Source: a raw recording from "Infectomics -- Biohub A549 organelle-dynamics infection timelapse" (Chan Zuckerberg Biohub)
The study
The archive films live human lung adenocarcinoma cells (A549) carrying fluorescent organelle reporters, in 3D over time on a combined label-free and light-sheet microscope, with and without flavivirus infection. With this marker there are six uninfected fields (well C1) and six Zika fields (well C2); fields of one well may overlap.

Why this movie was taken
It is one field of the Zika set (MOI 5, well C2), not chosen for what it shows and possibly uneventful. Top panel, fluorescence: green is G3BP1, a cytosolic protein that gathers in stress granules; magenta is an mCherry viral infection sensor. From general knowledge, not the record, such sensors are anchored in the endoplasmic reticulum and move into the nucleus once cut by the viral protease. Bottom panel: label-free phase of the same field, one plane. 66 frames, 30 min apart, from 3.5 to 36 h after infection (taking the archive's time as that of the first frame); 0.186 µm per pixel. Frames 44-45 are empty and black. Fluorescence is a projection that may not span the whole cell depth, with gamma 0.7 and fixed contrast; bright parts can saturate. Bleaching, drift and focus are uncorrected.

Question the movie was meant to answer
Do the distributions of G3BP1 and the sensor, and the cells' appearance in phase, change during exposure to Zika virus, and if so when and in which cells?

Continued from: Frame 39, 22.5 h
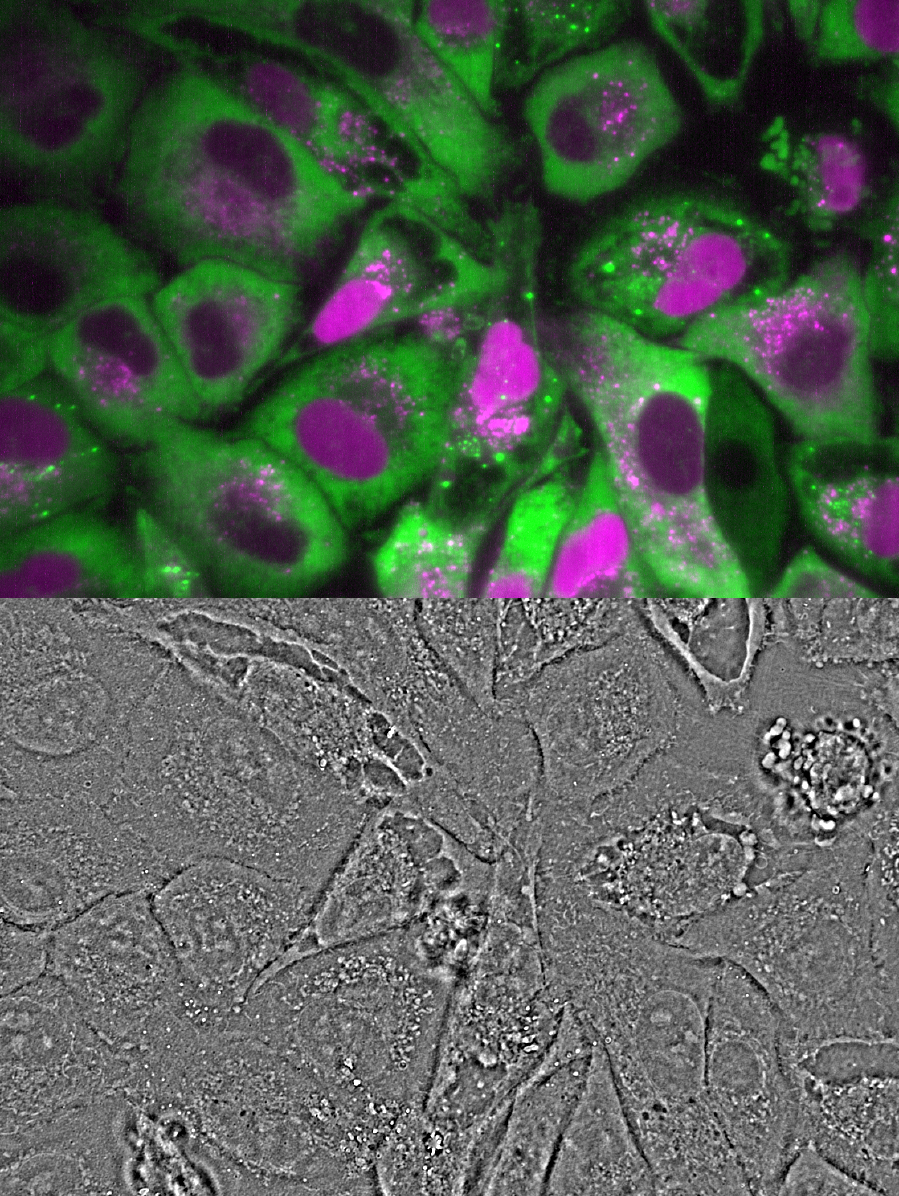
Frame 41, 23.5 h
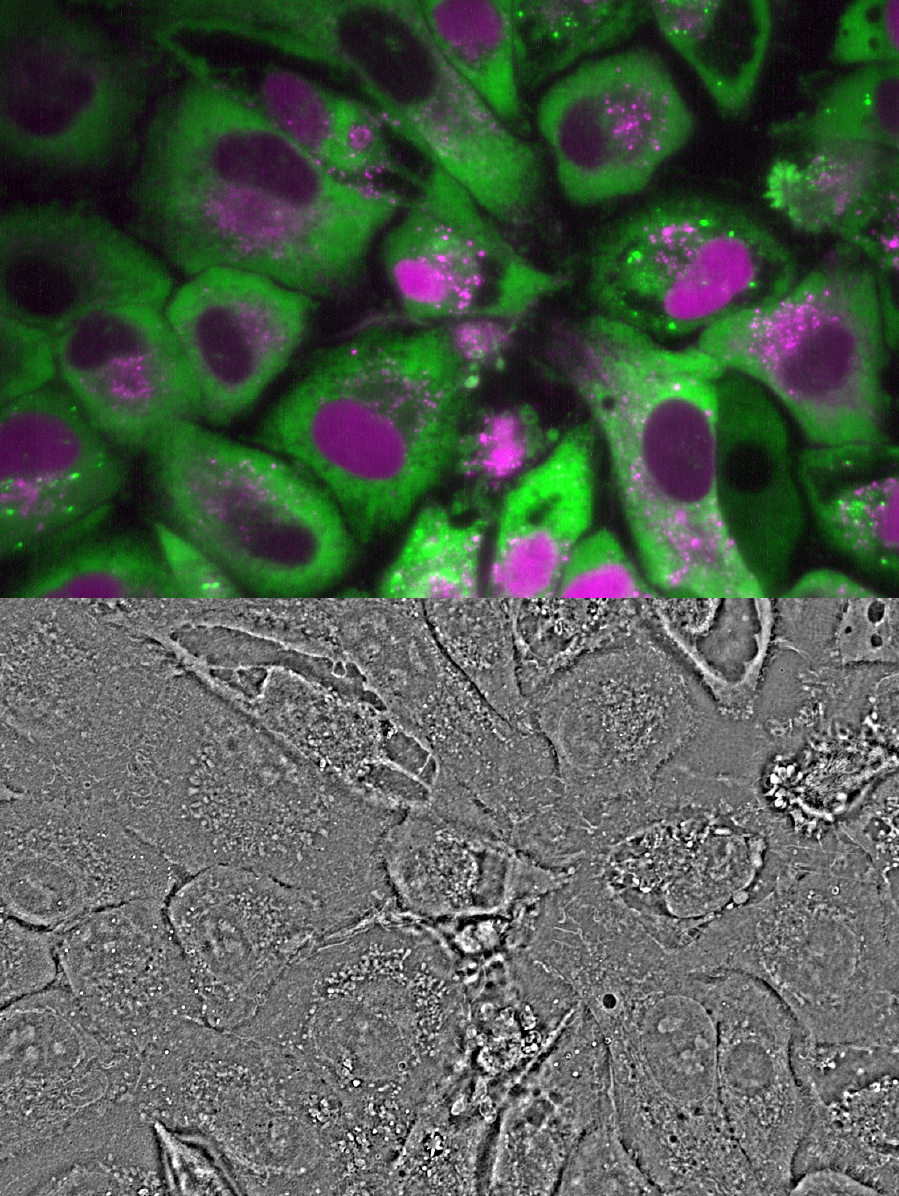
Collapse is spreading among the sensor-positive cells. The central cell with the lobed nucleus held more G3BP1 foci around its cleared cytoplasm at 23.0 h, then collapsed by 23.5 h. Its nucleus became a small sensor remnant within a coarse phase body, and most of its G3BP1 signal disappeared. Such abrupt loss could mean that soluble protein leaked through a failing membrane, or that the contracting cell partly left the projected depth. Stress granules enlarged or multiplied just beforehand.

The blebbed upper right-hand cell kept sensor in its nucleus at 22.5 h but lost most of it by 23.0 h, while G3BP1 fragments remained. This suggests late permeabilisation, probably secondary necrosis after apoptosis.

The vacuolated spindle cell withdrew its long tail and rounded between 23.0 and 23.5 h as its nucleus shrank sharply, from about 125 to 80 µm², so it may be next. A strongly G3BP1-expressing cell at the bottom has newly opened G3BP1-poor compartments. Beside the newly collapsed cell, a cell with moderate nuclear sensor stays spread, with diffuse G3BP1, and dark-nucleus neighbours also remain intact, so damage is still selective.

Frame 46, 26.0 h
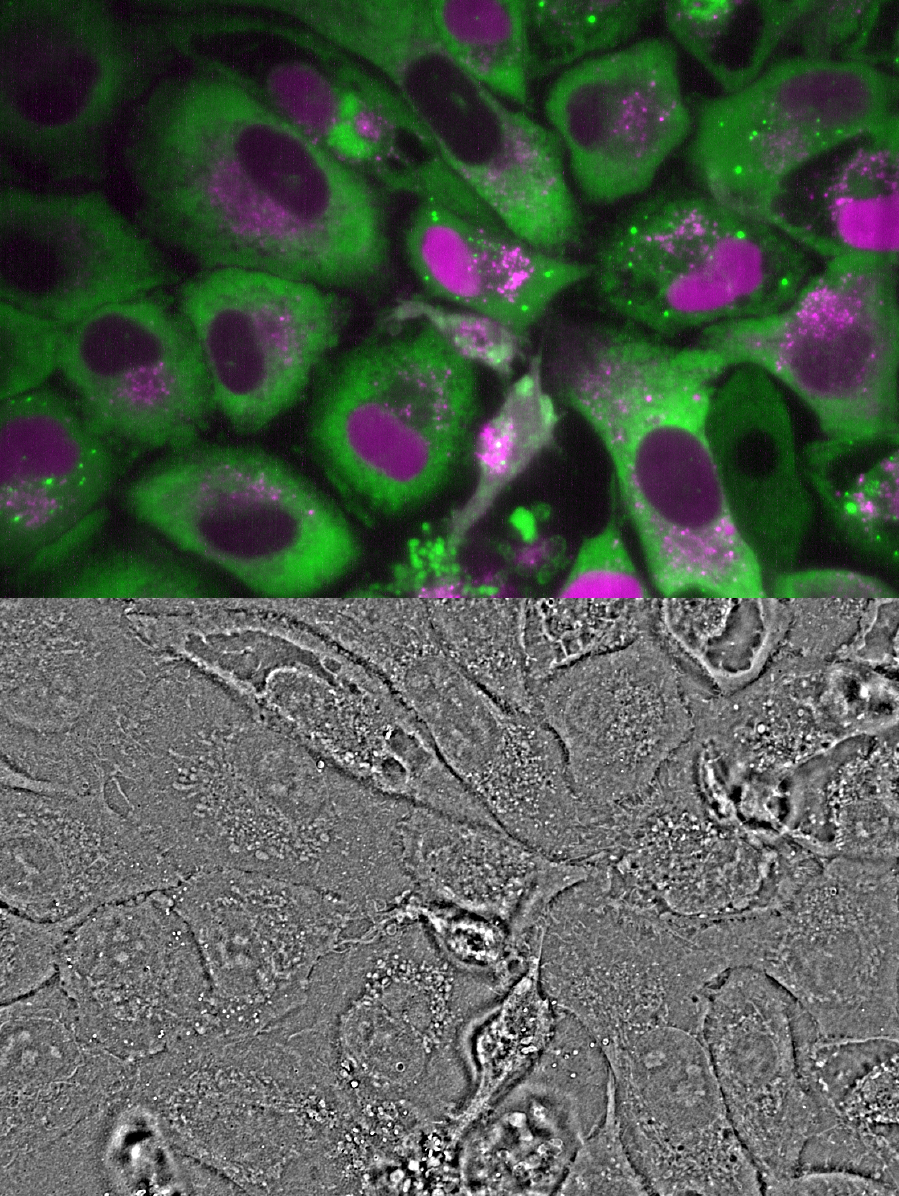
Infected cells are splitting between death and survival, and collapse is proving less than final. The vacuolated spindle cell has recovered its form: its large compartments disappeared by 24.0 h, G3BP1 refilled the cytoplasm, and small peripheral foci are present at 26.0 h. Its nucleus stays sensor-filled but regains little size, about 95 µm² against 125 µm² before it rounded. Vacuolation can therefore be reversible, perhaps by compartments draining or fusing with the surface, although the cell is not fully restored.

The two collapsed central cells also retain some structure. The lower one extended a ruffled fringe at 24.5 h and is a spindle by 26.0 h; the upper one also has processes. Both contain dim, diffuse G3BP1 mixed with sensor, implying some sealed, adhesive cytoplasm without an effective nuclear barrier, although lasting viability is uncertain.

The strongly G3BP1-expressing bottom cell did die. Its compartments enlarged around a sensor-rich nucleus by 24.5 h; by 26.0 h only G3BP1 clumps, hollow blebs and faint sensor remain, with its speckled neighbour also fragmented. The large cell keeps its foci and nuclear sensor, so stress granules need not mean imminent death.

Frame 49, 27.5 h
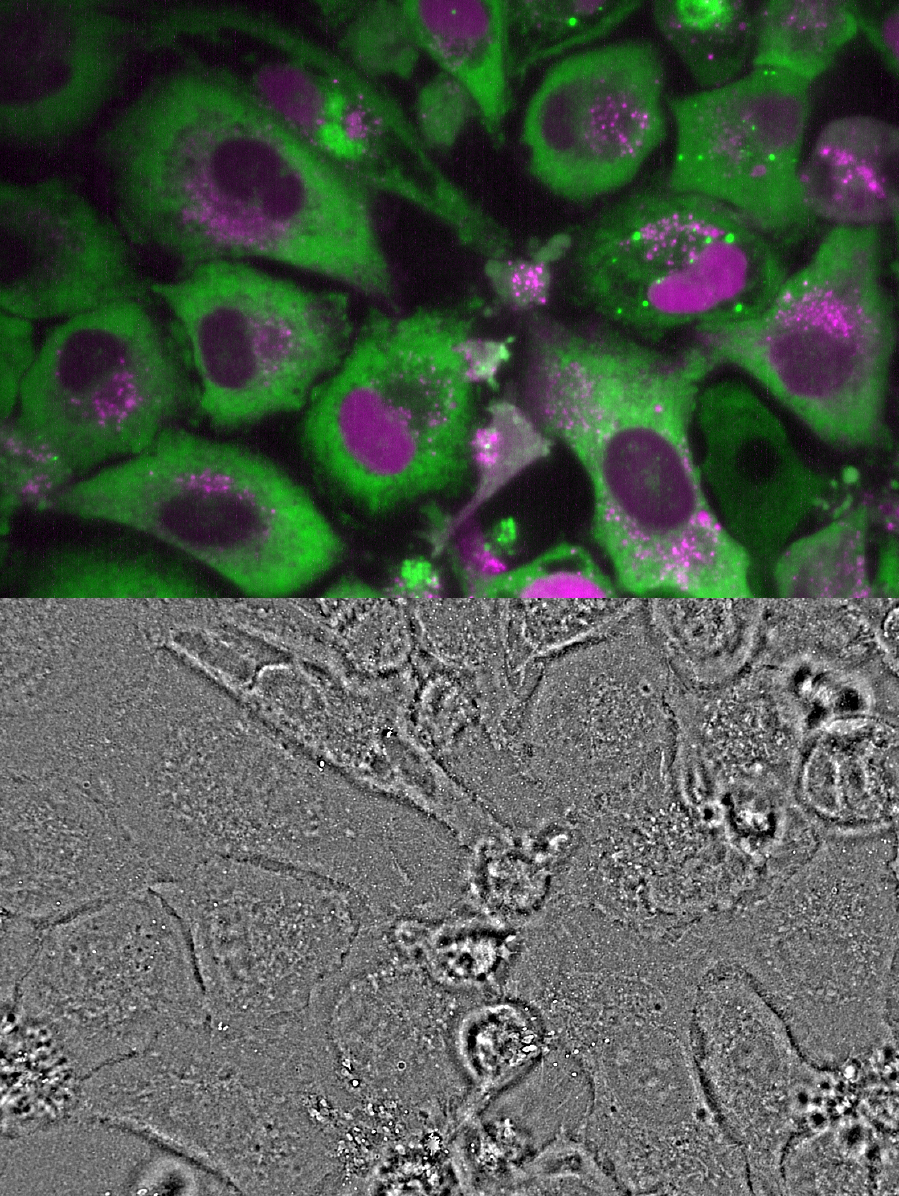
Collapse now overtakes cells with and without stress granules, and the vacuolated spindle cell's recovery proves only temporary. At 27.0 h it still had a sensor-filled nucleus, shrunken again to about 80 µm², and small G3BP1 foci. By 27.5 h it is a small blebbed body with dim G3BP1 and no nuclear sensor. A right-edge cell follows the same course, its bright nuclear sensor lost as it rounds. In both, sensor puncta survive, which fits leakage of soluble mCherry and G3BP1 through failing membranes while vesicles still hold their contents. Two foci-bearing cells also go: the left-edge cell is granular phase debris by 26.5 h, and the lower-right one swells, then breaks up by 27.0 h.

An upper cell with a dark nucleus instead appears to divide. It contracts to a smooth spindle by 27.0 h, and at 27.5 h two dim bodies lie in line along its old axis, each with coarse phase texture and no nuclear exclusion of G3BP1. Mitosis explains this pair better than death, so the cell cycle continues beside the collapses. The lower collapsed central cell has rounded again in phase, which argues against lasting viability. The large cell still keeps its foci.

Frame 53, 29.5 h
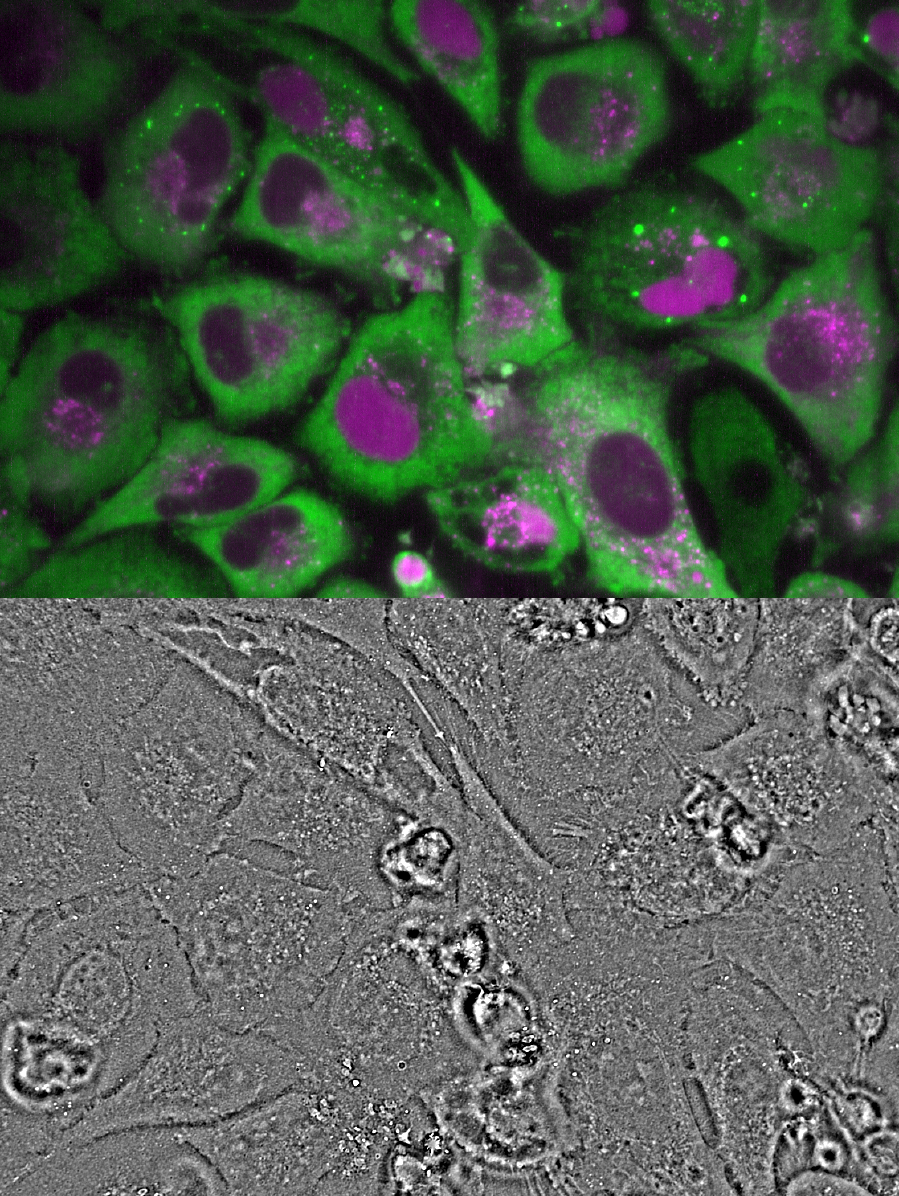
Zika-exposed cells are still dividing amid the deaths. The upper dark-nucleus cell's visible daughter regains a G3BP1-free nucleus and respreads by 28.0 h. The lower-left dark-nucleus cell rounds by 28.0 h, splits by 28.5 h and leaves two respreading daughters, and the large upper-left cell follows half an hour later. These daughters rebuild nuclei low in sensor, so they are either uninfected or below detectable protease activity. By 29.5 h one upper-left daughter carries many small G3BP1 foci that its sister lacks. These are probably stress granules, which again need not track sensor cleavage.

Infection damage continues elsewhere. A bottom cell with a bright sensor nucleus opens large G3BP1-poor compartments, and by 29.5 h the nuclear signal is compact and uneven, probably reflecting virus-driven vacuolation. The upper spindle cell's dense perinuclear G3BP1 clump disperses from 29.0 h as fine foci appear, consistent with condensates remodelling. The large cell keeps its foci.

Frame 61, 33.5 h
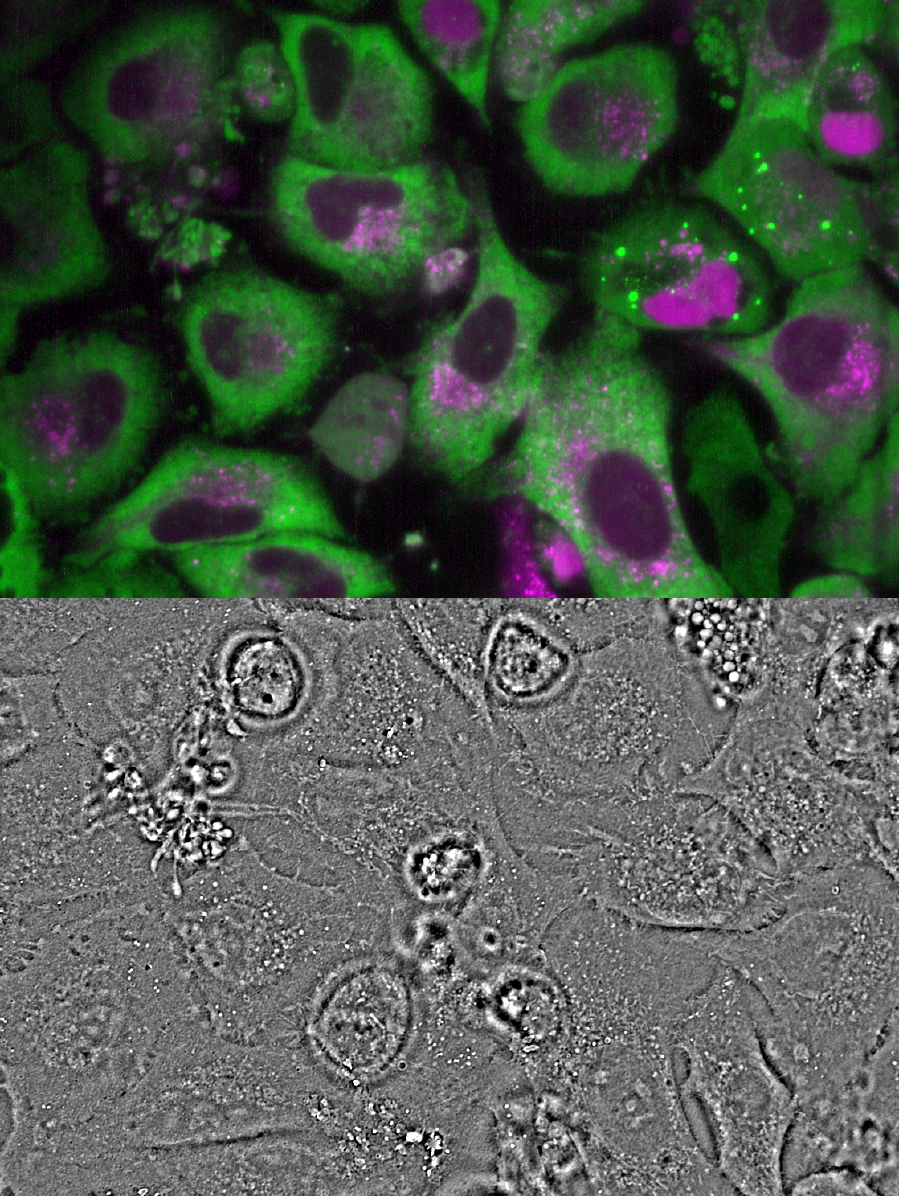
Deaths continue, and the upper-left sisters part ways. The foci-bearing daughter keeps many foci into 32.0 h while its nucleus stays low in sensor, then is a granular, shrunken body by 32.5 h and fragments, as in apoptosis. Its sister gains only a few small foci at 30.0-30.5 h, loses them by 32.0 h and stays spread. A cell can therefore die without strong sensor cleavage, and persistent foci accompany death in this pair. The upper spindle cell, despite its dispersed clump, collapses by 30.5 h. The vacuolated bottom cell contracts around a bright sensor nucleus by 33.0 h, then loses its G3BP1 while some sensor remains, fitting rupture.

The central cell, long sensor-positive without foci, now loses its nuclear barrier in order of cargo. At 32.5 h, still spread, about two thirds of its nuclear sensor has spilled evenly into the cytosol while G3BP1 stays excluded. By 33.0 h it has retracted and G3BP1 is mixed too; by 33.5 h it is round. Small mCherry escaping before larger G3BP1 assemblies fits a leaky envelope at mitotic entry, though early death is possible. It also shows that the nuclear signal was soluble.

The large cell keeps its foci, and the right-hand cell's foci have become larger and brighter.

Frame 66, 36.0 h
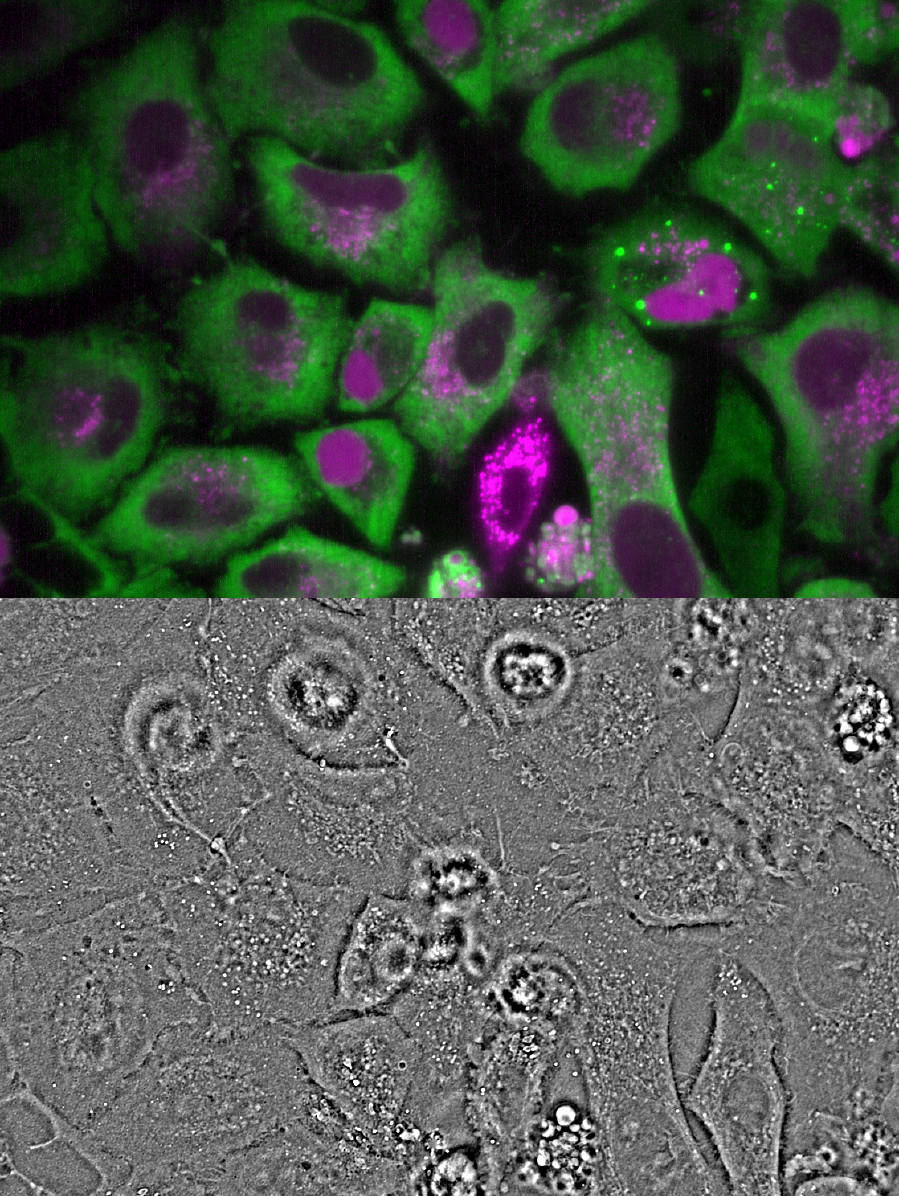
The rounded central cell was in mitosis, not dying, so a sensor-positive cell can still divide. It stays round at 34.0 h, elongates with blebbed edges at 34.5 h and leaves two daughters by 35.0 h. Both exclude G3BP1 from re-formed nuclei, and sensor concentrates there again; in the lower one it rises from 35.0 h to roughly its mother's former nuclear level by 36.0 h. Earlier daughters rebuilt nuclei low in sensor, so this probably reflects nuclear import of already cleaved, soluble mCherry, perhaps with continuing cleavage. Respreading into the projected depth may add brightness but cannot explain the nuclear enrichment.

A sensor-rich, G3BP1-poor cell entering from below keeps a dark nucleus amid intense puncta, so high sensor abundance alone does not produce the nuclear signal. At the upper right, a cell with a bright sensor nucleus collapses into a granular, blebbed body by 34.5 h.

The large cell keeps its foci, while its right-hand neighbour's have become fewer or dimmer, consistent with partial stress granule dissolution. At 36 h, responses remain strikingly uneven: dark-nucleus cells stand intact beside dividing, foci-bearing and dead cells.

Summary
Zika translates its genome at the ER into a polyprotein cut partly by a viral protease, which should free the sensor's mCherry to enter nuclei. G3BP1 stays cytosolic during normal translation and can condense when translation stalls. Until about 10 h the A549 cells migrated, traded space and divided (5.5-8 h), with diffuse G3BP1 and nuclei low in sensor. From about 10-11 h nuclear sensor climbed in the large cell and several central neighbours, and by 16 h it was unmistakable. G3BP1 foci, probably stress granules, appeared in a left-edge cell at 14 h and filled the large cell by 19 h. G3BP1-poor compartments, probably swollen ER, opened in a lower-left cell by 15.5 h and in the large and central cells from 16.5 h. From about 21.5 h cells collapsed or blebbed, yet the large cell kept its nuclear sensor and foci to 36 h. Dark-nucleus cells kept dividing, and one sensor-positive cell entered mitosis at 32.5 h; its daughters regained nuclear sensor by 36 h.

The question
Yes, but only in some cells. At 3.5 and 6.5 h interphase nuclei hold little sensor and G3BP1 is diffuse; at 11 h the nuclear rise is faint but selective, and by 16 h convincing. At 23.5 h sensor-filled nuclei, G3BP1 foci and phase-visible vacuoles or collapse stand beside intact, dark-nucleus cells. At 36 h that contrast remains. The responses are loosely coupled: some sensor-positive cells never show clear foci, and some foci-bearing cells have little nuclear sensor. Three uninfected fields, at the same contrast and over the same hours, show cells dividing but no clear nuclear sensor gain, spreading foci, large G3BP1-free compartments or wave of collapse. In two of them no measured nucleus exceeded about 2.1 times its perinuclear sensor level, against more than 7 here. A second Zika field shows nuclear gain, foci and collapse again. Infection is thus the likeliest cause, though there is one well per condition, and per-cell attribution needs an independent infection marker.

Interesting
1. The spindle cell's large vacuoles vanished by 24 h and its cytoplasm refilled, but its nucleus regained little size, and the cell collapsed by 27.5 h. Vacuolation may be a reversible stress within a decline that continues. The vacuole loss is clear; ER origin is a guess. Film an ER-lumen marker with a fluid-phase endocytic dye, and follow many vacuolated cells.

2. The large cell kept G3BP1 foci and nuclear sensor for about 17 h, its foci becoming fewer and larger, while other foci-bearing cells died. Long-lived condensates may be compatible with survival, but whether they protect is unknown. Stain for eIF3, poly(A) RNA and viral RNA, test dissolution with cycloheximide, and compare survival in G3BP1/2 knockouts.

3. Two upper-left sisters diverged with little nuclear sensor in either. One held many foci from 29.5 h and died by 32.5 h; the other showed a few at 30-30.5 h, cleared them and survived. Low protease activity, uneven inheritance or signals from dying neighbours could explain this. Confidence is low, from one pair. Track sister pairs in both wells, then stain for NS3, double-stranded RNA and cleaved caspase-3.

